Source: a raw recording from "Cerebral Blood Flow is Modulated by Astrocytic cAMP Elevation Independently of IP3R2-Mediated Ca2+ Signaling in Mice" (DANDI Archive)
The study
The authors ask whether a rise in cAMP in mouse cortical astrocytes, the cells that wrap the brain's blood vessels, changes vessel diameter, and whether that needs calcium release through the IP3 receptor type 2. bPAC, a bacterial enzyme that makes cAMP under blue light, is expressed in astrocytes by AAV.

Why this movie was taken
It is one of many recordings, made across bPAC and control mice, awake or anaesthetised; it was not chosen for what it shows and may be uneventful. An awake 10-week-old male C57BL/6j bPAC mouse is filmed from above with a one-photon macroscope over somatosensory cortex. Left: red astrocytic calcium indicator, brighter when calcium rises; vessels are dark and single cells are not resolved. Right: smoothed change from the first 14 s (mid-grey none, white brighter, black dimmer; limits ±64.1%). Blue light is on from 14.2 to 15.2 s; the even flash then is light leaking into the camera. The clip is an excerpt, 0 to 89.4 s, 150 frames about 0.6 s apart, each averaging 3 raw frames. Motion and bleaching are uncorrected; blood volume, movement and bleaching also change brightness. Spatial scale not recorded.

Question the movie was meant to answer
Does the astrocytic calcium signal change after the blue-light pulse and, if so, when, where and in which direction?

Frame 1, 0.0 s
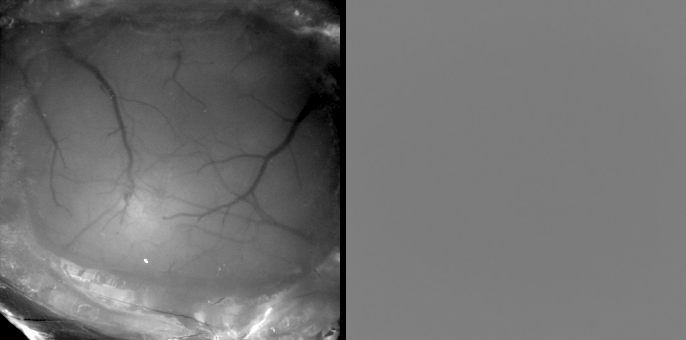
Cortical astrocytes tile the tissue beneath these surface vessels, and their endfeet wrap the vessels that dive into the cortex, placing them between neurons and blood supply. In other work, neuromodulators such as noradrenaline, released with arousal or movement, activate Gq-coupled receptors on astrocytes. IP3 then opens IP3R2 on the endoplasmic reticulum and cytosolic calcium rises, often across many cells at once. cAMP is a separate messenger, normally made by the cell's own cyclases. Here bPAC will make it on command inside astrocytes, testing whether cAMP alone can recruit calcium or alter vessel tone.

Before the blue light, the astrocyte population is at its awake resting level: the change map is almost uniformly flat, so no wave or local surge is under way. The indicator signal is strongest in a patch beside the lower end of the central vessel, probably because more virus reached astrocytes there, although uneven illumination could contribute; static brightness does not mean higher calcium. Branching pial vessels stand out dark because haemoglobin absorbs light and blood carries no indicator. Their diameter matters for reading later frames, since dilation and added blood volume would dim the signal even if astrocytic calcium stayed constant.

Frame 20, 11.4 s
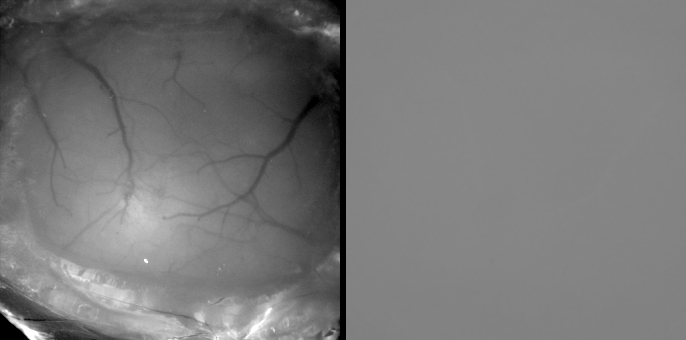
The astrocyte population stays close to its resting calcium level through the last seconds before the blue light, with small shared ups and downs but no wave, hotspot or vessel-following rise. The cortex moves together between about 2% below and 3% above its mean, cresting near 5 s and again at 11.4 s. The bone and window margin outside the cortex follow with only a fraction of that amplitude, as expected if they mainly pick up light scattered from the labelled tissue. A flickering lamp is therefore an unlikely cause, and in the same mouse under anaesthesia, in another recording of this study, the baseline is about ten times steadier. The fluctuation probably comes from the awake brain itself, through weak astrocytic calcium, blood volume or both.

The pial vessels keep their course and show no clear change in width, so there is no sign of a large shift in blood volume dimming the indicator. No arousal-like, IP3-driven surge of the kind known from other work is evident here. The astrocytes will therefore probably meet the cAMP pulse from a quiet state, and a later response must exceed these few percent to count as an answer to it.

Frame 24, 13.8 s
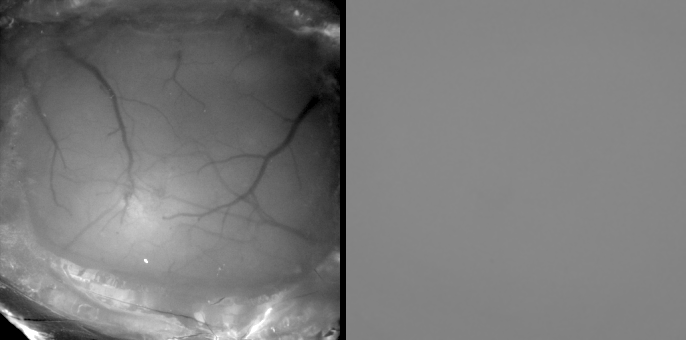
The astrocytes are still near rest at the end of the baseline, with the blue light due in about half a second. The cortex settles back to about 1% around 12.6 to 13.2 s, then lifts to about 4% at 13.8 s, slightly above its level at 11.4 s and the highest of the baseline. The lift has no focus or spread, but it is not even: cortex gains much more than the bone margin, so it probably comes from the tissue rather than the lamp. It resembles the earlier small ups and downs of the awake cortex and could be a weak, shared calcium rise or a small fall in blood volume. Its course cannot be followed, because the pulse comes next.

The pial vessels keep their width and branching, so there is no visible sign of a change in tone. bPAC has low activity in the dark, although its expression raises resting cAMP in some cells (PMC8522238), so astrocytic cAMP is presumably near its resting level. This indicator cannot report it.

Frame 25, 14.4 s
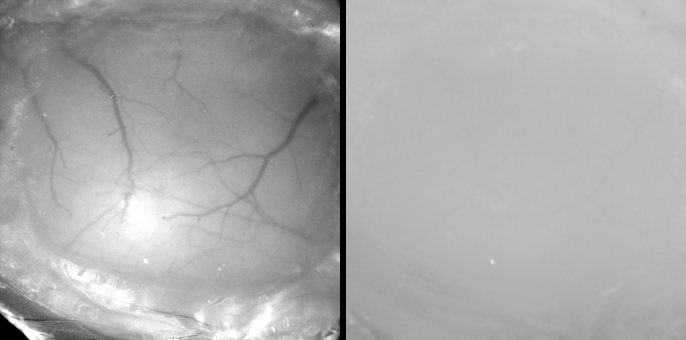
BPAC is now being switched on: blue light excites its flavin and the enzyme begins converting ATP to cAMP inside the astrocytes. In other work, bPAC stays active for several seconds or more after the light ends, so a one-second pulse should let cAMP keep building beyond it. The calcium indicator cannot show this directly.

The astrocytes' calcium cannot be read at this moment. The signal jumps by roughly a quarter within one frame step, across cortex and the surrounding bone and window margin alike, which fits stimulation light leaking into the camera. Faint vessel and margin outlines in the change map probably reflect how that light is absorbed or scattered, not where astrocytes respond. A small calcium change could be hidden beneath it.

The pial vessels keep their width, as expected so soon after onset. Any calcium or vascular response must be judged once the light is off, against the baseline drift.

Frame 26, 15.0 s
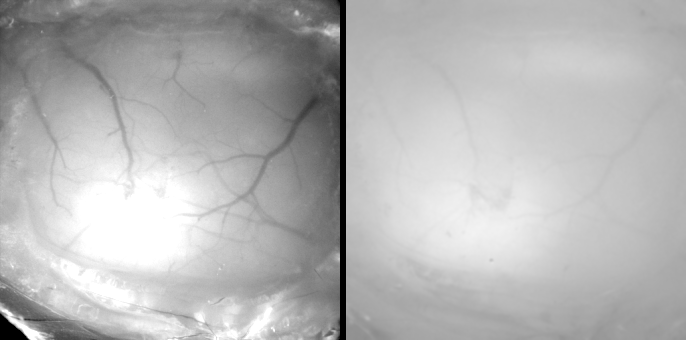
The astrocytes may be starting to raise calcium while bPAC is still being driven, because the signal now has tissue structure that the even flash of 14.4 s lacked. It has climbed from about a quarter above baseline to roughly 55% in the strongly labelled patch and to 30 to 40% over most other cortex, with a weaker focus in the cortex opposite. The lower window margin barely changes and the upper margin already dims, probably because the frame catches the end of the pulse and holds less leak. Pial vessels lag as darker lines at unchanged width, as expected if the added light comes from labelled tissue rather than from dilation or leak alone.

This is under a second after onset. In other cells, cAMP made by bPAC opens cAMP-gated channels maximally within about 1.2 s of a brief flash (PMC8522238), so an early effect is possible. Blue light can also directly and transiently brighten some red calcium indicators without calcium (PMC4846379), which would likewise favour labelled tissue. Whether the rise outlasts the pulse should help separate these. Next to the central vessel's lower end, a small wedge rises less. Neighbouring tissue that is brighter still goes on rising, so the camera is not at its limit there; weaker labelling or an overlying vessel could explain it.

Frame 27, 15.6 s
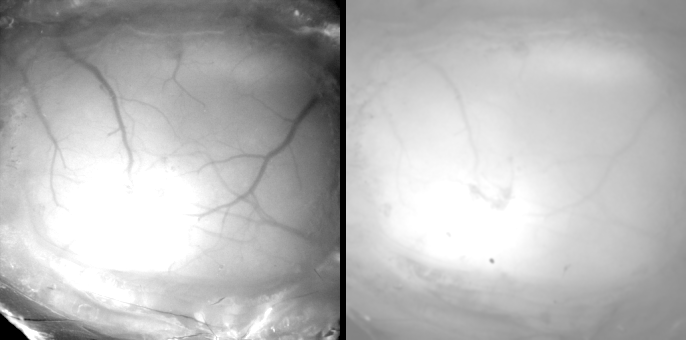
The astrocytes are now very probably raising calcium. The blue light has been off for about 0.4 s, yet the indicator signal keeps climbing across the cortex while the upper margin falls back as the leak ends and the lower margin stays flat or dims. Leak alone cannot do both. The heavily labelled patch now reaches the map's upper limit of about 64%, and the weaker focus in the opposite cortex strengthens too. The cortex rises broadly rather than by a wave travelling out of the patch, as expected if bPAC acts in many cells at once.

How cAMP would release calcium this fast is not shown; IP3R2 is one candidate. Light-driven brightening of the indicator can outlast a pulse, but should not keep growing in the dark, so it is now less likely as the sole cause. In a control mouse from the same study, the signal after the same pulse is already within a few percent of baseline at this time, which also argues against a light effect on the indicator alone.

The pial vessels stand out against brighter tissue without clear widening. The wedge still lags, at a little over 50%, beside tissue at the map's limit.

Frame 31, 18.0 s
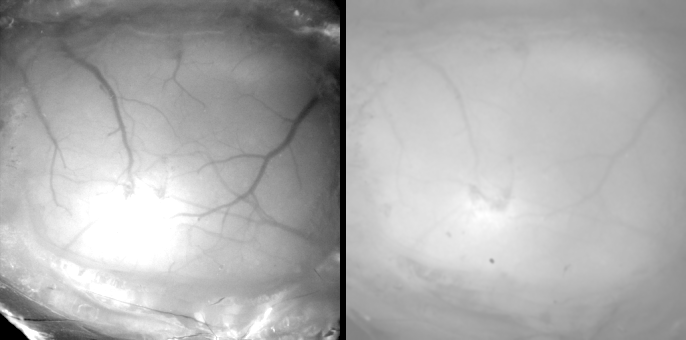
The astrocytes' calcium appears to have peaked and is now falling, though it remains well above baseline. The signal is greatest at about 16.2 s, a second after the light ended, when typical cortex is nearly 50% up and the heavily labelled patch saturates the map most widely. It then declines across the cortex. By 18.0 s most cortex is still roughly 30 to 40% up and the heavily labelled patch about 55%. The saturated area shrinks as a broad elevation subsides, so it need not be a retreating wave.

Growth for a second in the dark strengthens the case for calcium over a direct light effect. Pumps returning calcium to the store or out of the cell probably drive the fall, even if cAMP persists. Startle does raise astrocytic calcium in other work (PMC6981284), but it is a weaker candidate here: a control mouse of this study given the same pulse shows no comparable rise, and this mouse responds strongly to a 3 s pulse even under ketamine-xylazine. Those recordings favour bPAC, although only one control was compared.

The wedge also peaks at 16.2 s, at about 58%, so it follows its neighbours with a smaller gain. Pial vessels show no clear widening.

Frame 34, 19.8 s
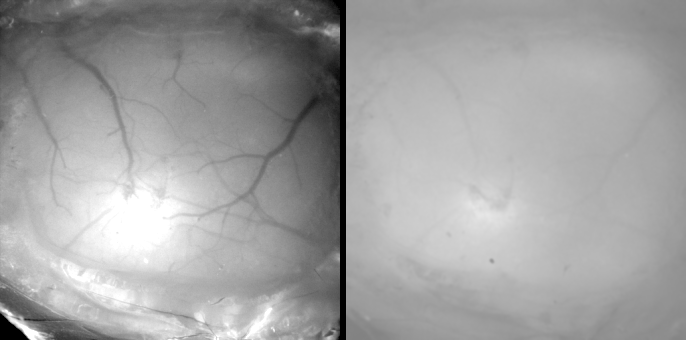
The astrocytes keep clearing calcium, and most of the cortex falls together. The rise, about 35% at 18.0 s, drops a little in each frame to roughly 25 to 30% by 19.8 s. The heavily labelled patch beside the wedge stays highest, a little over 40%, but also declines. No front moves through the tissue and no second rise appears, so each cell is probably lowering its own calcium, with SERCA refilling the endoplasmic reticulum and plasma-membrane pumps exporting the rest. cAMP may still be raised, in which case it is not holding calcium at its peak, but the indicator cannot show this.

More blood could also dim the signal. However, the pial vessels show no clear widening, and their outlines fade in the change map as the surrounding tissue falls towards their smaller change. Falling astrocytic calcium therefore explains most of the decline better, although small dilations or capillary changes would escape this view. The cortex remains well above the baseline drift more than four seconds after the pulse.

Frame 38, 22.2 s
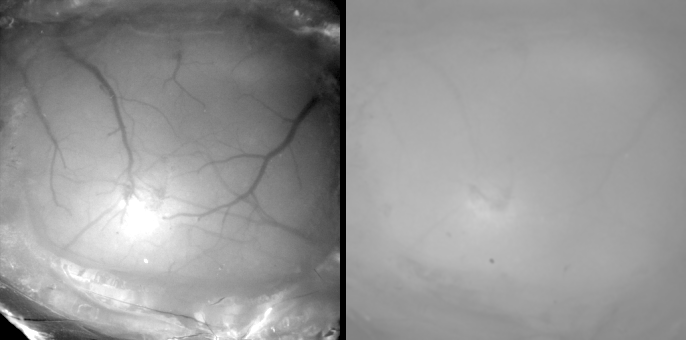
The astrocytes' calcium is still falling toward rest, a little more slowly than just after the peak and in steps. Most of the cortex goes from roughly 25 to 30% above baseline to about 20% by 22.2 s, with a near pause between 20.4 and 21.6 s. Slower clearance is expected as pumps and exchangers work on less cytosolic calcium, and the indicator's own unbinding may add to the tail. The last frame brings a larger drop of about 3%. The window margin loses only about 1% with it, much as it followed the small tissue fluctuations before the light, so the step probably belongs to the cortex rather than the lamp. Small shared changes in calcium or blood volume in the awake animal could be riding on the decay.

The heavily labelled patch around the wedge stays highest, at about 32%, but slowly loses its contrast with its neighbours, again without a moving front or renewed rise. If cAMP remains raised, it is not triggering a second visible release. The pial vessels show no clear widening, so a large dilation is not needed to explain the dimming.

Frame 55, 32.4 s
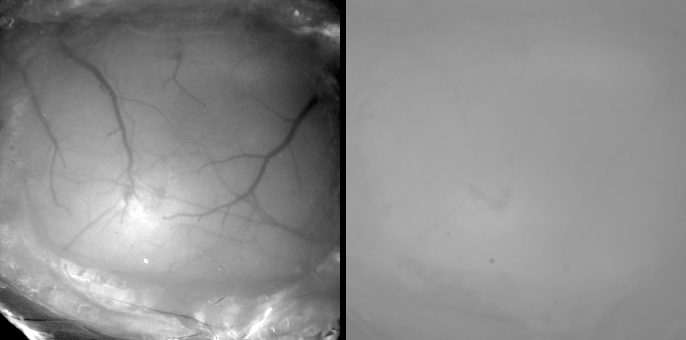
The astrocytes have cleared most of their calcium rise, but the rest does not simply drain away. The cortex falls from about 20% above baseline to about 14% by 24.0 s, climbs back to nearly 20% around 28 s, holds at 16 to 18% until 31.8 s, and is about 15% at 32.4 s. The heavily labelled patch stays higher, at 25 to 29% through most of this time and about 23% at the end, so its local excess has shrunk but not gone.

The lingering elevation could be calcium still being cleared, or sustained by cAMP or slow entry from outside. The window margin follows at roughly half the cortical size, as scattered light from the tissue would. In the same mouse under anaesthesia, after a longer pulse, a tail of about 11% is still present at this time and declines smoothly, which makes an illumination drift or an arousal effect unlikely to explain all of it. The shallow hump near 28 s has no such counterpart there, so it probably reflects small calcium or blood-volume fluctuations of the awake state.

The pial vessels keep their width while their outlines become faint in the change map. A thin branch running from the patch toward the lower margin is an exception and stays slightly darker than its surroundings, so a little more blood there is possible.

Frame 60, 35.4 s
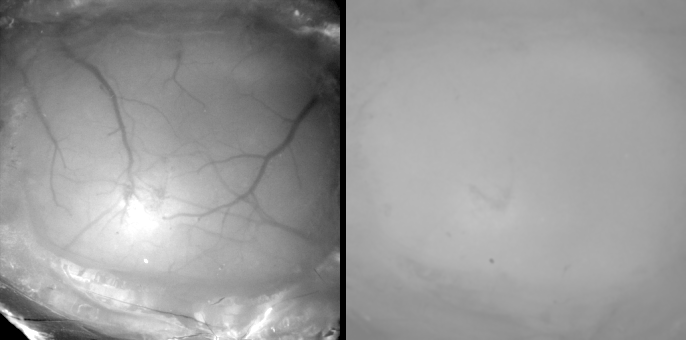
The astrocytes may be raising calcium a second time, modestly and across much of the cortex. After a dip to about 12% at 33.0 s, the signal climbs over successive frames to roughly 22% above baseline by 35.4 s, a gain of about 10% in 2.4 s. Cortex gains two to three times more than the lower window margin and so stands out from it again, while the wedge lags as it did after the pulse. The margin's smaller share fits light scattered from the tissue, so the source is probably the cortex rather than the lamp.

The rise is broad, without a travelling front. Some twenty seconds after the light, lingering cAMP could be promoting renewed release, but a spontaneous arousal or movement, with noradrenaline acting through IP3, is at least as plausible in an awake mouse. Rises of this size also occur in an awake control mouse of this study, and none occurs in this mouse under anaesthesia. The pial vessels keep their width; a fall in capillary blood volume could also brighten the signal. Whether the rise persists will help decide.

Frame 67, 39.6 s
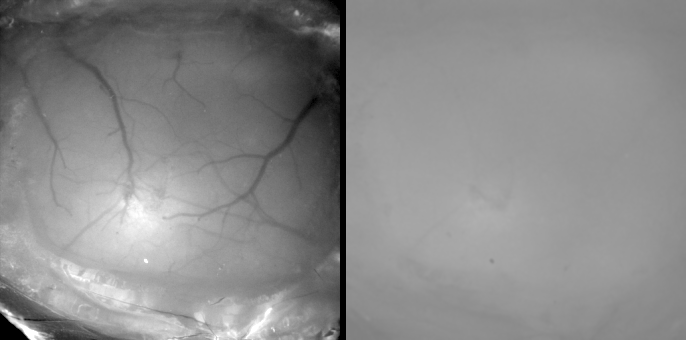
The astrocytes' second, smaller rise ends within this interval, so it behaves as a transient rather than a new sustained level. The cortical signal is near its crest of about 20 to 25% above baseline at 35.4 to 36.0 s. It eases first on the central vessel's side, while the cortex near the opposite trunk holds its level until about 38 s; then all of it falls to roughly 13% by 39.6 s, its level before the rise. The window margin dims too, though less, as scattered light would. A climb and fall lasting several seconds is compatible with a calcium release and its reuptake.

A brief trigger, such as arousal-linked noradrenaline, fits this shape a little better than steadily raised cAMP, but cAMP could have made the cells more excitable; neither is measured.

The central vessel brightens slightly more than the tissue beside it at about 37 to 38 s, as expected from a little less blood or a very slight narrowing, but any change in width is under 3% and close to the measurement noise. The branch running from the heavily labelled patch toward the lower margin stays faintly darker than its surroundings, as it has since about 20 s, so a lasting small excess of blood there is possible. These opposite, small signs do not show that blood volume drives the transient.

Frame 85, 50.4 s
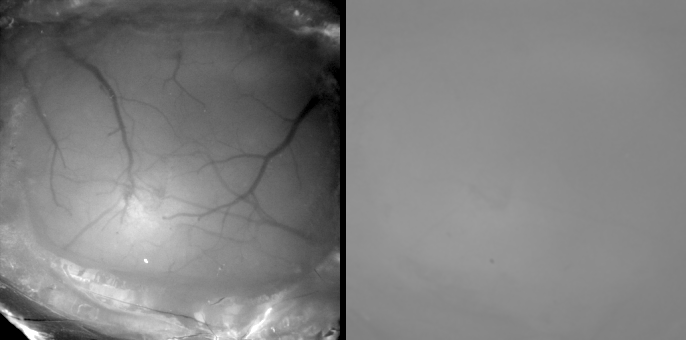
The astrocytes probably go through a third small calcium transient here, about 11 s after the second crested. The cortical signal keeps falling to roughly 5 to 10% above baseline by 43.2 s, climbs to about 18% near 46.8 s, then returns to roughly 5 to 8% by 50.4 s. Cortex again gains more than the lower window margin, the wedge lags, and no front travels. Its low point lies below the 10 to 15% tail, so calcium is nearly back at rest and lingering cAMP is not holding it up.

Repetition favours recurring arousal-linked IP3 release, or stores made more excitable by cAMP. Such rises do not require bPAC: in a control mouse of this study, shared rises of 10% or more recur, one of them before the light has any lasting effect. Vasomotion, the slow rhythm of vessel tone near 0.1 Hz known from other work, could also modulate brightness through blood volume, and in widefield imaging blood alone can mimic a sensor's signal (PMC12119086). The pial vessels show no clear width change here. The thin branch below the patch loses much of its darkness as the cortex brightens and regains it by 48.0 s, then fades a little by 50.4 s, so blood there may vary slightly with the transient.

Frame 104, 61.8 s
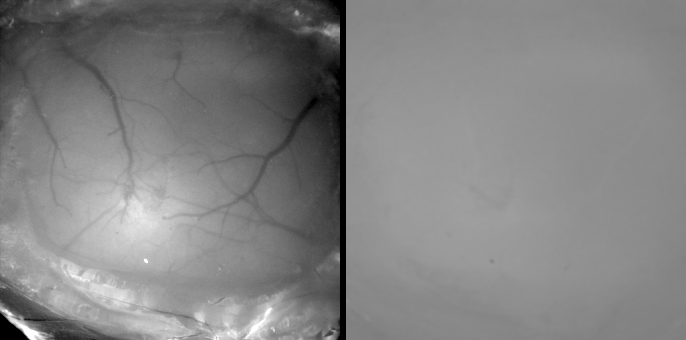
The astrocytes stay close to rest over these eleven seconds, passing only through several shallow, shared rises. The cortical signal moves between roughly 4 and 13% above baseline, with low crests near 52.8, 57.0 and 61.8 s and dips between them. Each crest stands only about 3 to 4% above its dips, the size of the ups and downs before the light, so none is a clear fourth transient. Cortex gains two to three times more than the lower window margin each time, the last lift included, so the tissue rather than the lamp is the likely source. Weak calcium release and small changes in blood volume remain hard to separate at this size.

These crests come about four to five seconds apart, unlike the 11 s between the two larger transients, so no single steady rhythm links them all. Irregular arousal fits at least as well as a steady oscillation driven by vasomotion or cAMP, though behaviour is not recorded here. The remaining small offset may be residual calcium.

The wedge stays faintly below its surroundings, in proportion to the remaining rise, as tissue with a smaller gain would. The pial vessels keep their width, so no late change in tone is visible.

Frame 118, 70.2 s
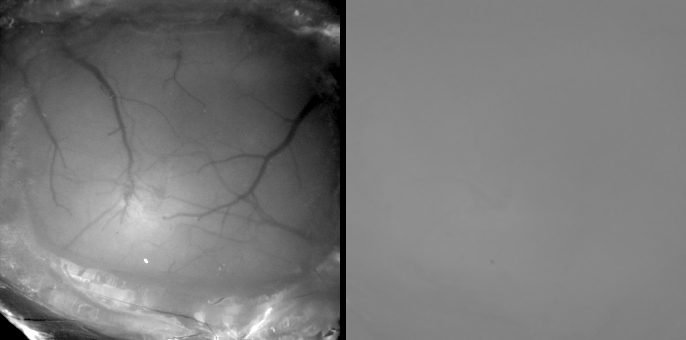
The astrocytes come back almost to their pre-light calcium level, about 55 s after the pulse, after one more small rise. The cortex dips to about 5% above baseline at 63.6 s, climbs to about 11 or 12% at 65.4 s, and then subsides. Its gain of roughly 6% in under two seconds is somewhat larger than the fluctuations before the light, but smaller than the transients near 36 and 46.8 s. It then falls together to only a few percent by 70.2 s, the lowest level since the light. The window margin dims less, so its contrast with the cortex nearly disappears, as expected if a small tissue signal is subsiding. Bleaching may deepen the fall.

The cells have therefore probably restored their calcium balance, and any cAMP still present is not sustaining a detectable rise. The wedge's lag fades along with the rise.

At 64.8 s, during the climb, both main pial trunks brighten by up to about 1% more than the tissue beside them, so slightly less blood could supply part of this small rise. The vessels do not measurably narrow, and that sign is gone within about two seconds. Nothing shows that dilation accounts for the later dimming.

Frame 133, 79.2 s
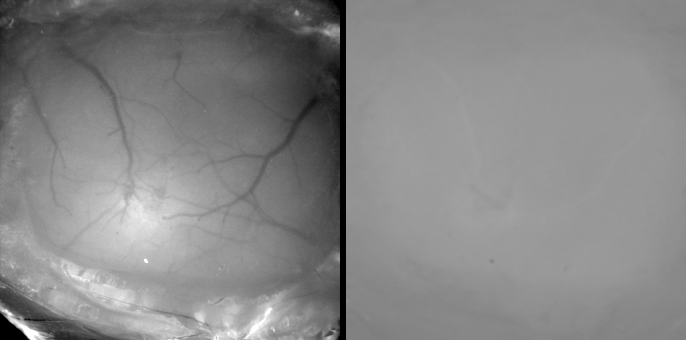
The astrocytes may be starting another small calcium rise, but the blood vessels could account for part of it. The cortex flickers at a few percent above baseline until 74.4 s, then climbs to roughly 12% by 79.2 s. It gains more than the lower window margin, and the wedge lags as in the earlier transients. No front travels, and the rise is still in progress, so its peak and duration are unknown.

The central vessel and the opposite pial trunk appear as faint bright lines in the change map, briefly at 72.0 s and more persistently from about 76 s, as they did for a moment at 64.8 s. They brighten about 1% more than the tissue around them, so they are absorbing less light relative to baseline, as expected from slightly less blood or slight narrowing. The opposite trunk keeps its measured width, and any narrowing of the central vessel is within about 3%, too small to call constriction. The image shifts too little for movement alone to draw lines along both vessels. Less blood would also brighten the cortex without more calcium. An arousal or movement could link both changes. About a minute after the pulse, a direct cAMP effect is possible but hard to assign.

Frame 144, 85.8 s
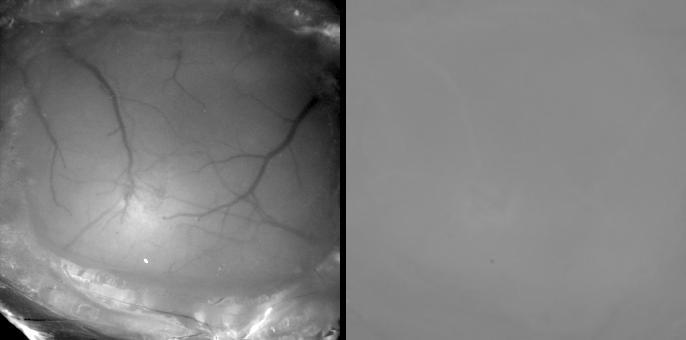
The astrocytes' late rise turns out to be brief. The cortical signal crests at roughly 12 to 13% above baseline, at 79.8 s on the central vessel's side and about a second later near the opposite trunk, then declines to about 5 to 6% by 85.8 s. The two sides overlap so closely that no front can be followed. A weak calcium release and reuptake fits this shape. Measured from the level just before it, the gain of about 10% matches the transients near 36 and 46.8 s; it looks smaller only because it starts nearer rest. It comes over 30 s after the last rise of this size, which again suits irregular arousal better than a cAMP-driven rhythm.

The central vessel's bright line is clearest around 81.6 to 82.8 s, about 1.5% above the tissue beside it, after the cortical crest, and it outlasts much of the fall. The vessel and tissue signals are therefore not simply one shared blood-volume change, though less blood could still supply part of the rise. The central vessel may narrow by a few percent, but the size depends on how its width is judged, and the tissue also shifts very slightly at the same moment. The opposite trunk does not measurably narrow. Slight narrowing of the central vessel is therefore possible, not shown.

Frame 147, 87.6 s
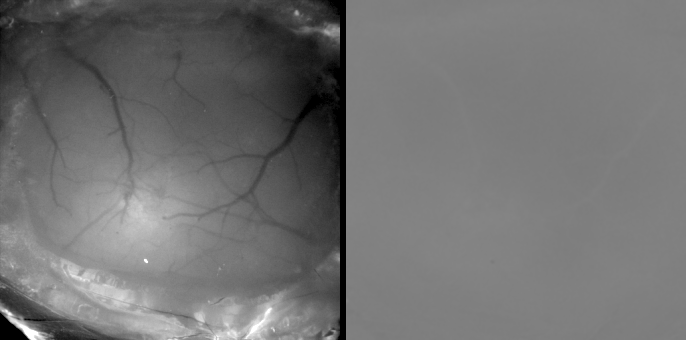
The astrocytes are back at about their pre-light calcium level, some 72 s after the pulse, so the late small rise has left no lasting elevation. The cortical signal falls from about 5 to 6% above baseline to within a percent or two of it by 87.6 s. The window margin dims by less over the same frames, as it would if it mainly receives light scattered from the cortex, so the step is probably in the tissue: a last fall of calcium, a little more blood, or both. The upper central cortex ends nearly 2% below baseline, slightly lower than its borders; bleaching or added capillary blood could cause that without calcium falling below rest.

Both main vessels still show as faint bright lines, a little under 1% above the tissue around them. By 87.6 s their own brightness is back near baseline, so the lines now exist mainly because the labelled tissue has dimmed below theirs, not because the vessels have become brighter. Neither changes clearly in width. If cAMP is still raised, it is not sustaining detectable calcium; the broad rise peaking near 16.2 s remains the main response.

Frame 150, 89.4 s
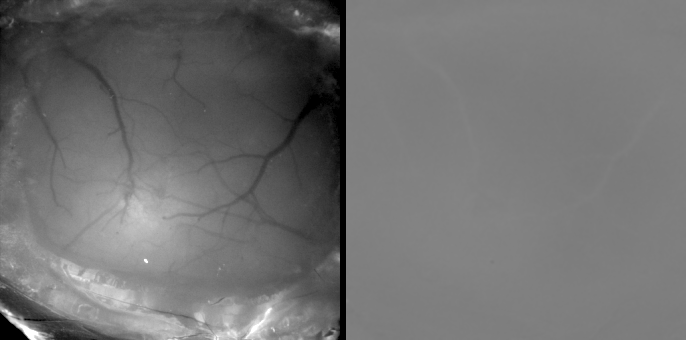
The astrocytes finish the excerpt at rest: cortical signal stays within a few percent of baseline from 87.6 to 89.4 s, with no new rise. The cortex between the two main vessels remains about 2% dimmer than baseline, lower than its surroundings. Bleaching or a little more capillary blood explains this at least as well as calcium falling below rest.

Both main pial trunks show as bright lines, a little clearer by 88.8 to 89.4 s, about 1.2% above the adjacent tissue. Their own brightness is within about 1% of baseline, so the lines mostly show labelled tissue dimming around vessels that have hardly changed. Narrowing is not needed to explain them, and neither width changes clearly.

Overall, astrocytic calcium very probably rose broadly after the pulse, peaked near 16.2 s and mostly cleared within tens of seconds, with smaller, irregular rises later. Other recordings of this study help with the cause: a control mouse shows no comparable rise after the same pulse, and this mouse responds even under anaesthesia, so bPAC is favoured over leak, indicator brightening or startle. Whether IP3R2 is the route is not tested here and needs mice that lack it.

